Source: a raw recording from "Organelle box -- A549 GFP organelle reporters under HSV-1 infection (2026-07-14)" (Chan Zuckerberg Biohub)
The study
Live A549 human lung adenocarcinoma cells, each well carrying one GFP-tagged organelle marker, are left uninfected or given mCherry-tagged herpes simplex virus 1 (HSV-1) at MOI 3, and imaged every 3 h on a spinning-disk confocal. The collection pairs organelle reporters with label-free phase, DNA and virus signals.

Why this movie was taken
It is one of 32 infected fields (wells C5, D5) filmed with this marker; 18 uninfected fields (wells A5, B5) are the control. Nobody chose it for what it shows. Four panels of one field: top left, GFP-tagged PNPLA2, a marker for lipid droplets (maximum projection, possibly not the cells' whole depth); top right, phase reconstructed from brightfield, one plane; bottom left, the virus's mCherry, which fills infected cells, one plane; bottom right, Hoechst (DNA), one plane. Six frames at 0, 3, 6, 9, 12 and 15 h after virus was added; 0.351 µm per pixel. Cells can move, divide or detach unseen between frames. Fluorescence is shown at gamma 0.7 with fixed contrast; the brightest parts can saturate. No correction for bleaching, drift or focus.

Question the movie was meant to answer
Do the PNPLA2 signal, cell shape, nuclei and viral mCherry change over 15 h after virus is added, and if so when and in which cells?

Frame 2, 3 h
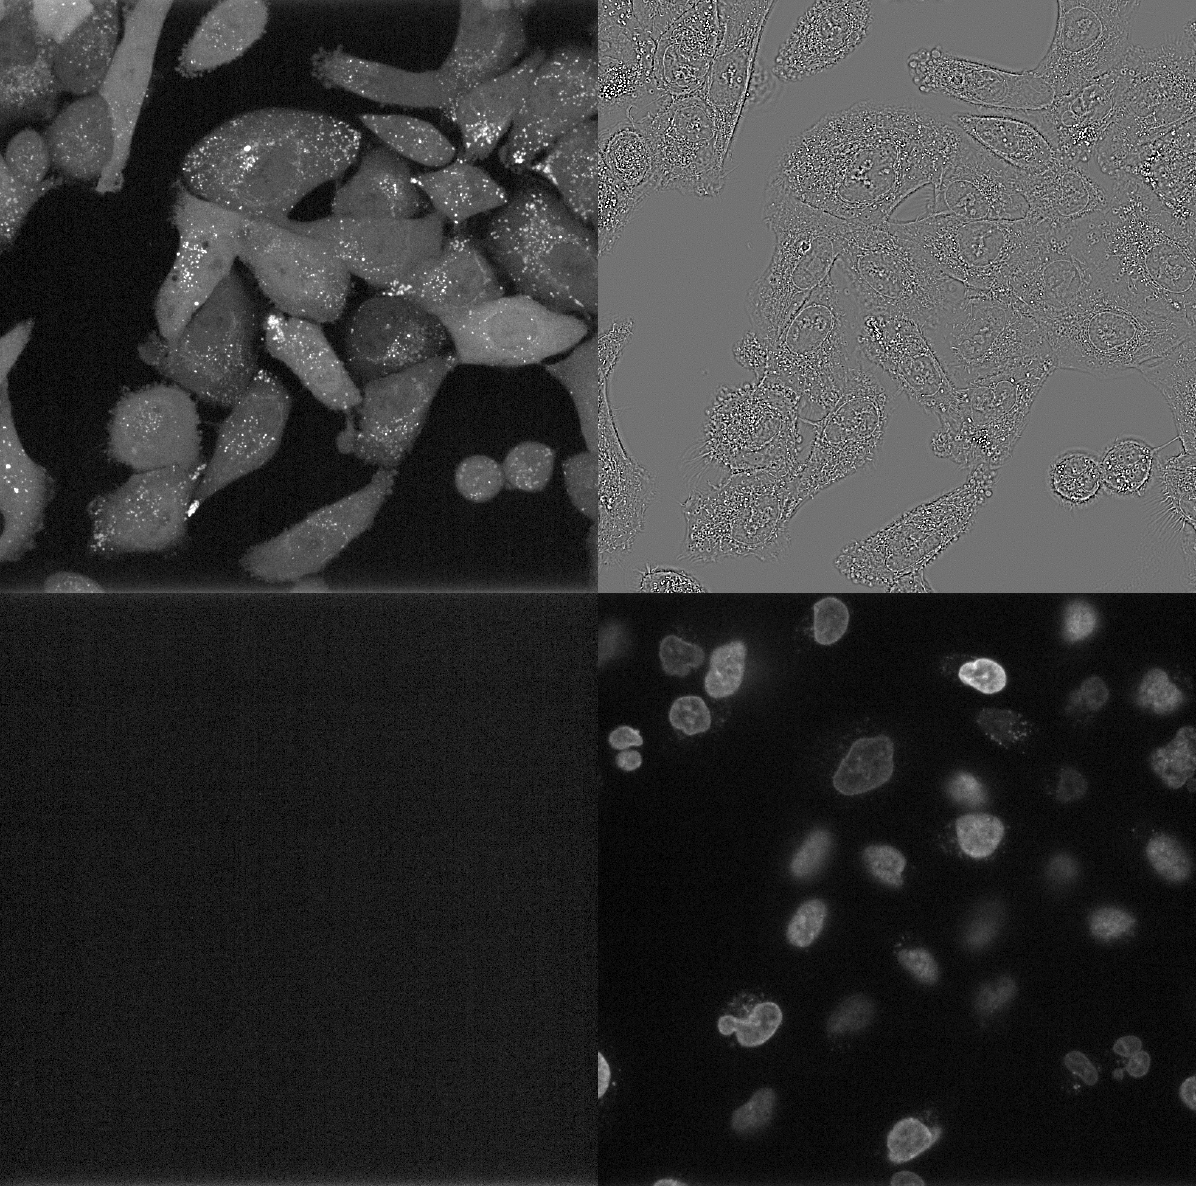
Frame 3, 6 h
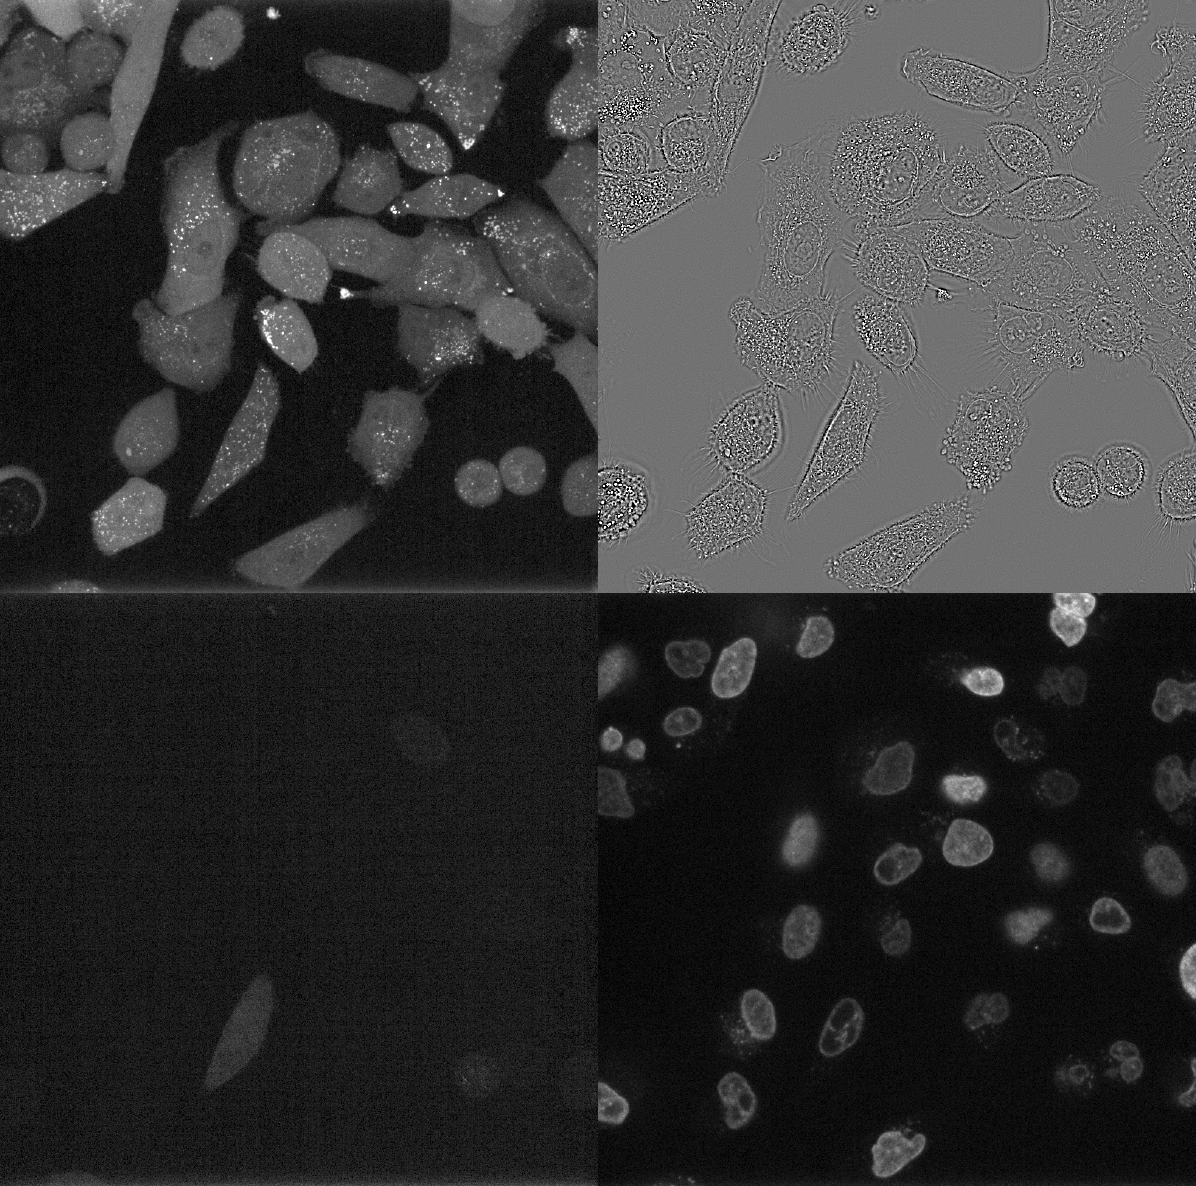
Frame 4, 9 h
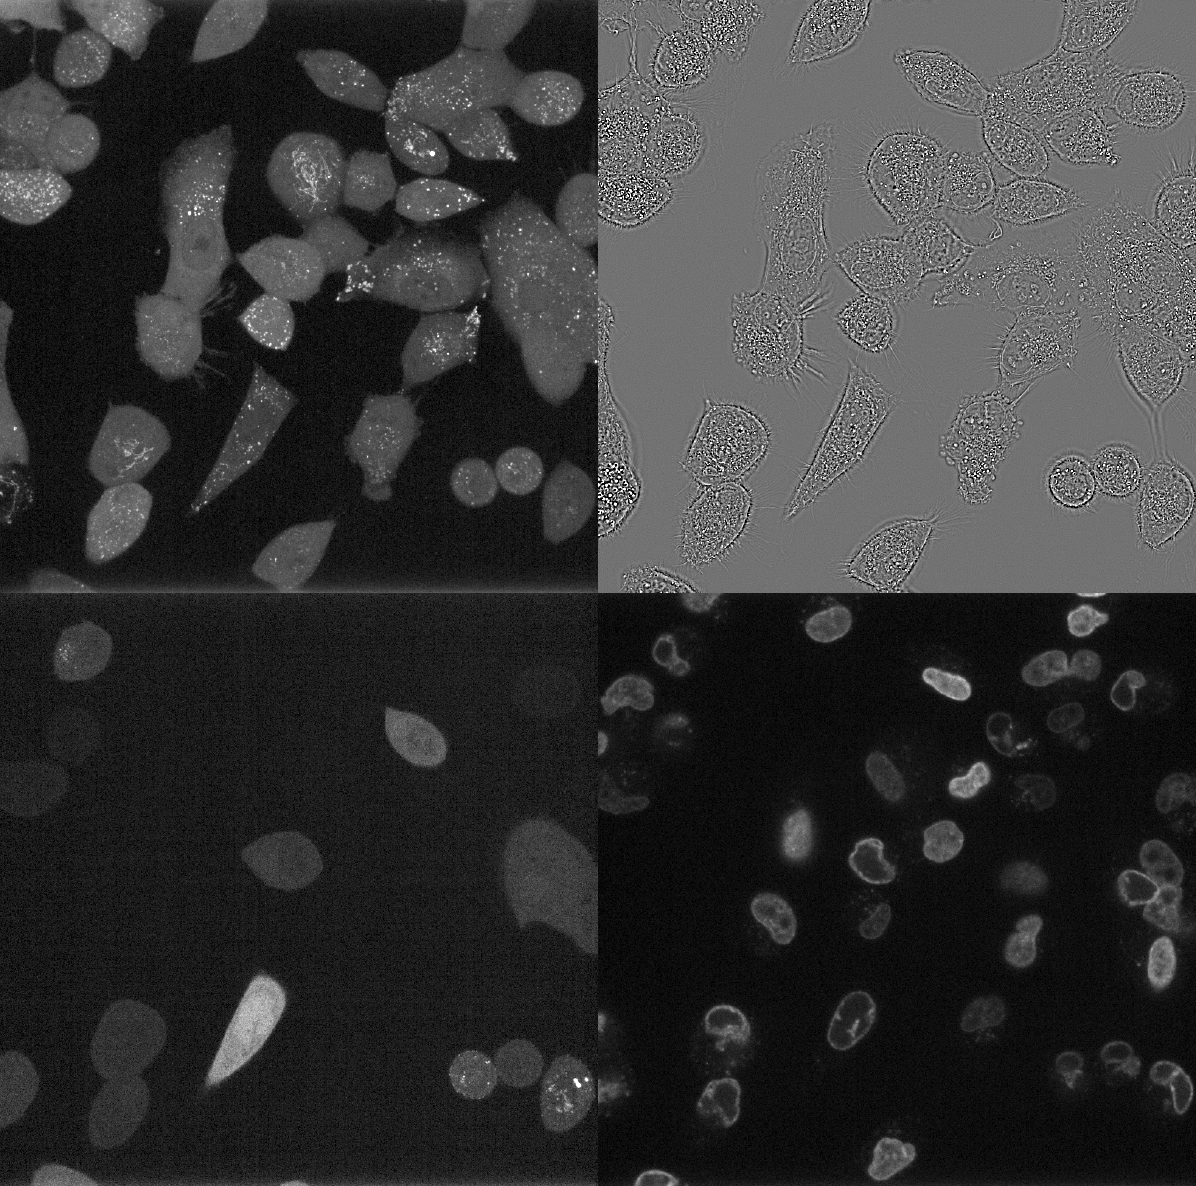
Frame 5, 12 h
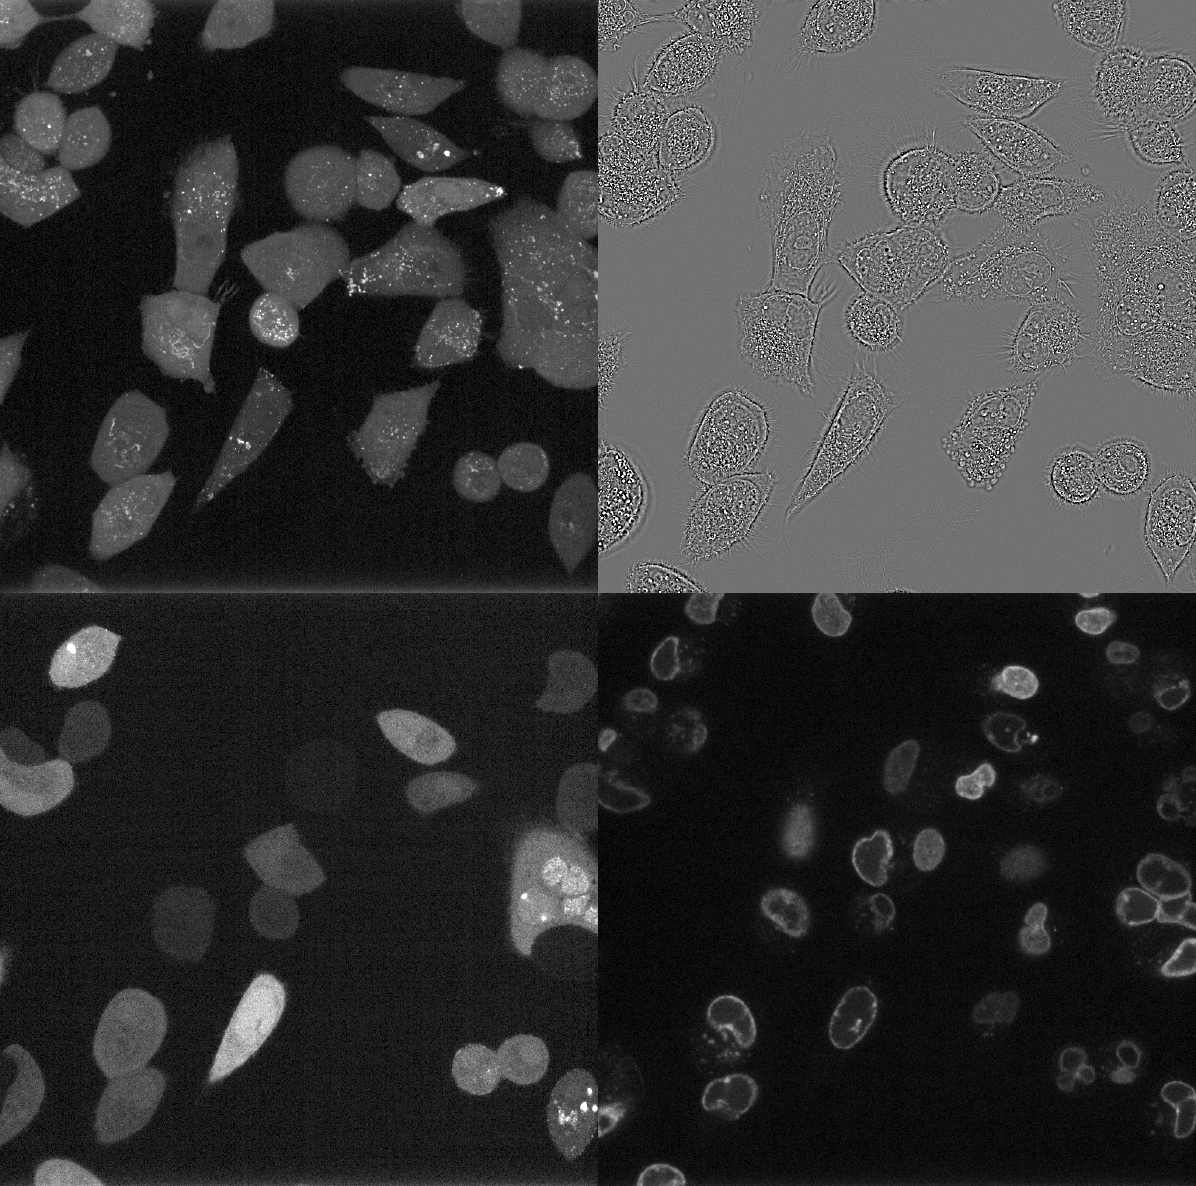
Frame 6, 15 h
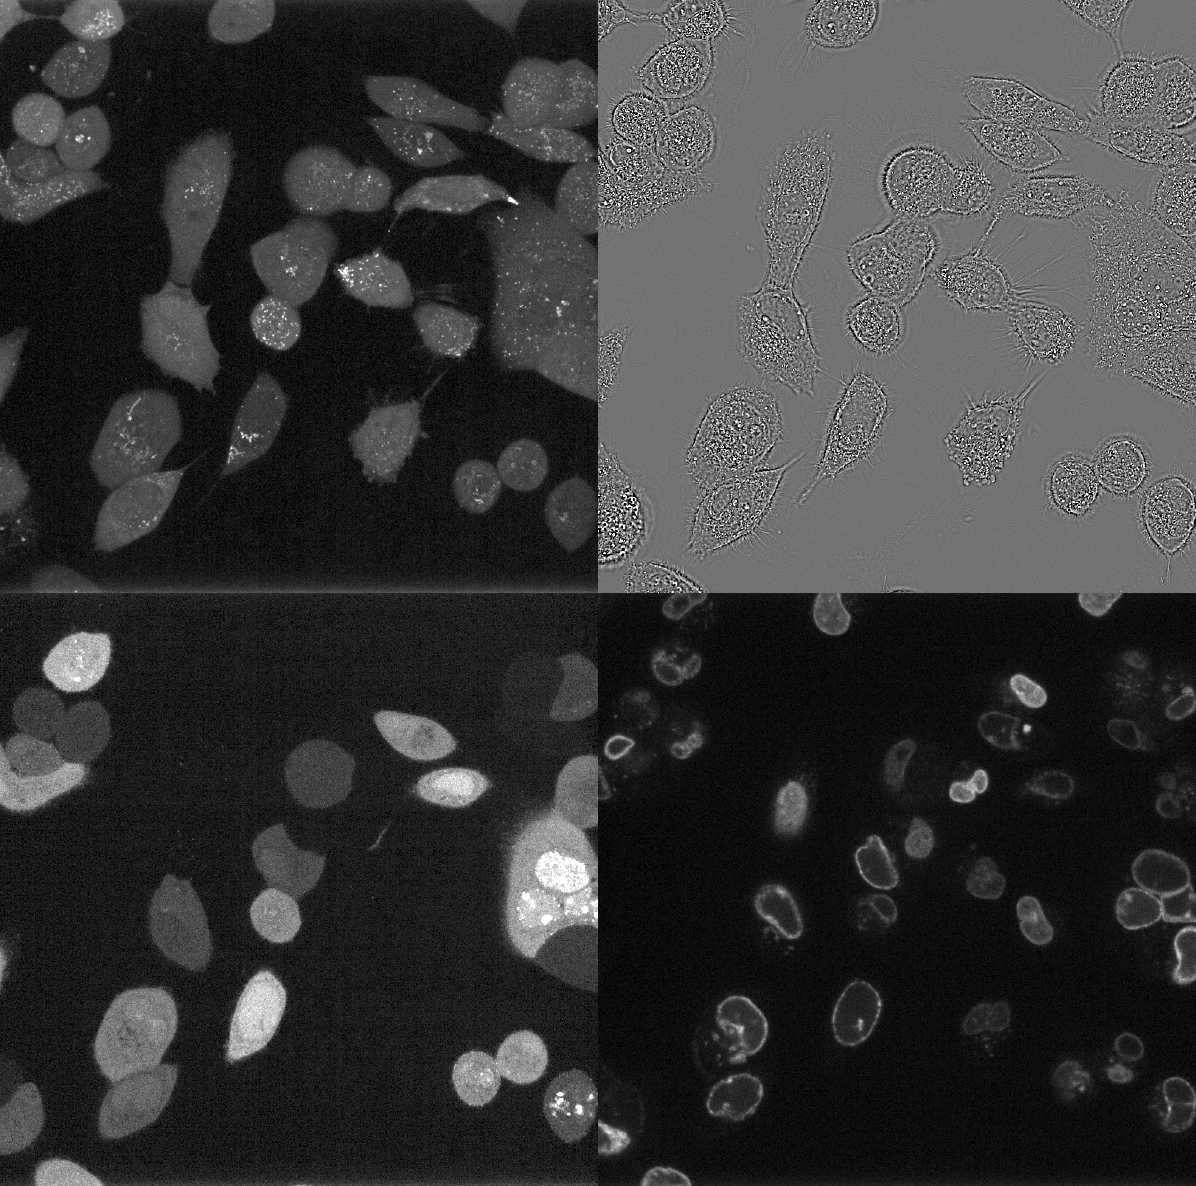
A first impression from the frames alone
PNPLA2 leaves the punctate pattern and forms threads or tangles in some cells exposed to virus. The frames show short bright threads, in places a tangle beside or over the nucleus, where the same cells earlier had puncta or haze. They come and go between 3 h frames and do not appear in every infected cell. The notes report similar tangles in two other infected fields and none as prominent in three uninfected fields. PNPLA2 is known to sit on droplets and in the cytosol, and to accumulate on ER when delivery to droplets is blocked. Inference: infection may move the lipase onto ER or mitochondrial membrane, line droplets up on microtubules, or bring the tagged protein onto filaments. The background explains none of these.

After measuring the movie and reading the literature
Fat-digesting enzyme briefly forms threads in herpes-infected wells
In 10 hand-identified lung cells across three herpes-treated fields, a tagged fat-digesting enzyme that normally sits in dots formed a tangle of threads, often near the time the virus's own signal appeared, while three untreated fields showed no clear tangles; what the threads are is unknown.

First, what is missing: no organelle marker, no single planes, no untagged PNPLA2, no rounded uninfected control, and only 3 of 32 infected and 3 of 18 uninfected fields were examined. The identity and cause of the threads are therefore untested.

PNPLA2 (ATGL) starts triglyceride breakdown on lipid droplets, and this reporter normally shows puncta over cytosolic haze. The first reader's threads are really in the images. In the main movie the round and lower-left cells at 9 h and the fibre-fringed cell at 12 h hold continuous, curved, partly branched threads near the nucleus, where a frame earlier there were puncta. Both other infected fields, from another well, have equally clear tangles; three uninfected fields have only dim short texture. Among shuffled detector-chosen crops, clear threads were scored in 13 of 36 late infected, 0 of 36 late uninfected and 0 of 24 zero-hour crops. These 13 crops are 9 cells, and I had seen the fields before. A whole-frame ridge measure did not separate the conditions.

In 9 of 10 hand-identified tangle cells, the tangle lay within one 3 h frame of first mCherry. That is suggestive only: random placement among four frames gives about 3% by my arithmetic, the cells were hand-picked, and four cells with late or coarser structures reduce it to 9 of 14. Three of the ten had no mCherry above background in the tangle frame; two turned positive later and one never did. In 4 of 7 cells with a following frame the tangle was largely gone 3 h later; the other three kept rods, beads or clumps. This fits the first reader's remark that threads come and go.

The raw data were reduced to a maximum projection. Overlapping or moving droplets could give some beaded threads (cells F, G) and cannot be excluded; the dense, evenly lit coils in A, D, E and H are harder to explain so. The threads do not follow mCherry or Hoechst, which argues against bleed-through; phase gave no match but that test had no positive control.

The most likely reading is recruitment to tubular membrane. The nearest opened paper, PMC7948757, shows mitochondrial networks and microtubule bundles at the juxtanuclear region in HSV-1; PMC3138737 describes PNPLA2 held on ER when delivery is blocked. What is left as new is the lipase reporter on threads, often transient, in infected fields. Searches found no such report, and the record has no paper. Next: organelle and tubulin markers, single planes, faster imaging around mCherry onset, untagged protein, and blind scoring of all 50 fields.

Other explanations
1. Cytoskeletal filaments or bundles carrying the tagged protein: about 20%. For: long curved lines; microtubule bundles reported around the juxtanuclear region in HSV-1. Against: branched, patchy segments and loops.
2. Droplets in rows, overlapping in the maximum projection, or moving during the z-stack: about 15%. For: beaded threads in F and G; only the projection is available, so this cannot be excluded. Against: evenly lit dense coils in A, D, E, H; crowded puncta in uninfected projections did not give clear threads in 36 late crops.
3. Ordinary dim organelle texture or autofluorescence made visible by rounding and cell compaction: about 13%. For: dim uninfected cells show a perinuclear reticulum, 4/36 uninfected crops were doubtful, and no rounded uninfected control was measured. Against: tangles are bright over intact haze; cell E lacked one a frame earlier when already compact; A and H lose most of theirs while staying round.
4. A tag artefact that needs infection: not separable from the main explanation.
5. Bleed-through or saturation: about 2%. Threads do not follow mCherry (z -1.9 to 2.4) or Hoechst (z -1.2 to 1.1).

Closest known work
Nearest opened: PMC7948757 (in part). HSV-1 stage reporter, MOI 3: mitochondria form networks centred on the juxtanuclear region and microtubules form bundles there. Same: virus, region, shape, early-to-late change. Differs: no PNPLA2, networks still present late, fibroblasts. Left as new: the lipase reporter itself on threads, often transiently.
PMC9262197 (in part): elongated, branched mitochondria and transient droplet enlargement in HSV-1; no lipase localisation.
PMC11045090 (in part): thin, elongated perinuclear mitochondria in HSV-1; no PNPLA2 in passages read.
PMC3138737 (in part): PNPLA2/ATGL on ER or ER exit sites when GBF1-dependent delivery is blocked; no infection.
PMC2586367 (in part): COPI promotes ATGL on droplets; no infection.
PMC6989686 (in part): ATGL at peroxisome-droplet contacts; no threads in passages read.
PMC13585023 (in part): HSV-1 and mitochondria; no PNPLA2 in passages read.
PMC8280141 (abstract): transient droplet rise after viral infection.
PMC7316345 (abstract): ATGL in hepatitis C assembly.
PMC8609356 (abstract): mitochondrial fragmentation in HSV-1, the opposite shape.

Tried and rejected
Whole-frame ridge totals and segment counts: did not discriminate; puncta and edges dominate, and 0 h and uninfected frames score as high or higher. Two earlier ridge scripts gave no output. Phase overlap: null, no positive control. mCherry and Hoechst overlap: null. Automatic nuclear tracks (54) contain duplicates and omissions, so no unbiased population lag test was made; timing rests on hand-placed cell centres. A strict time lock to mCherry onset was considered and narrowed because of late cases (tracks 11, 15, 24, 36). The left-edge cell was clipped; the spindle cell's coarse bars were not counted as a fine tangle.

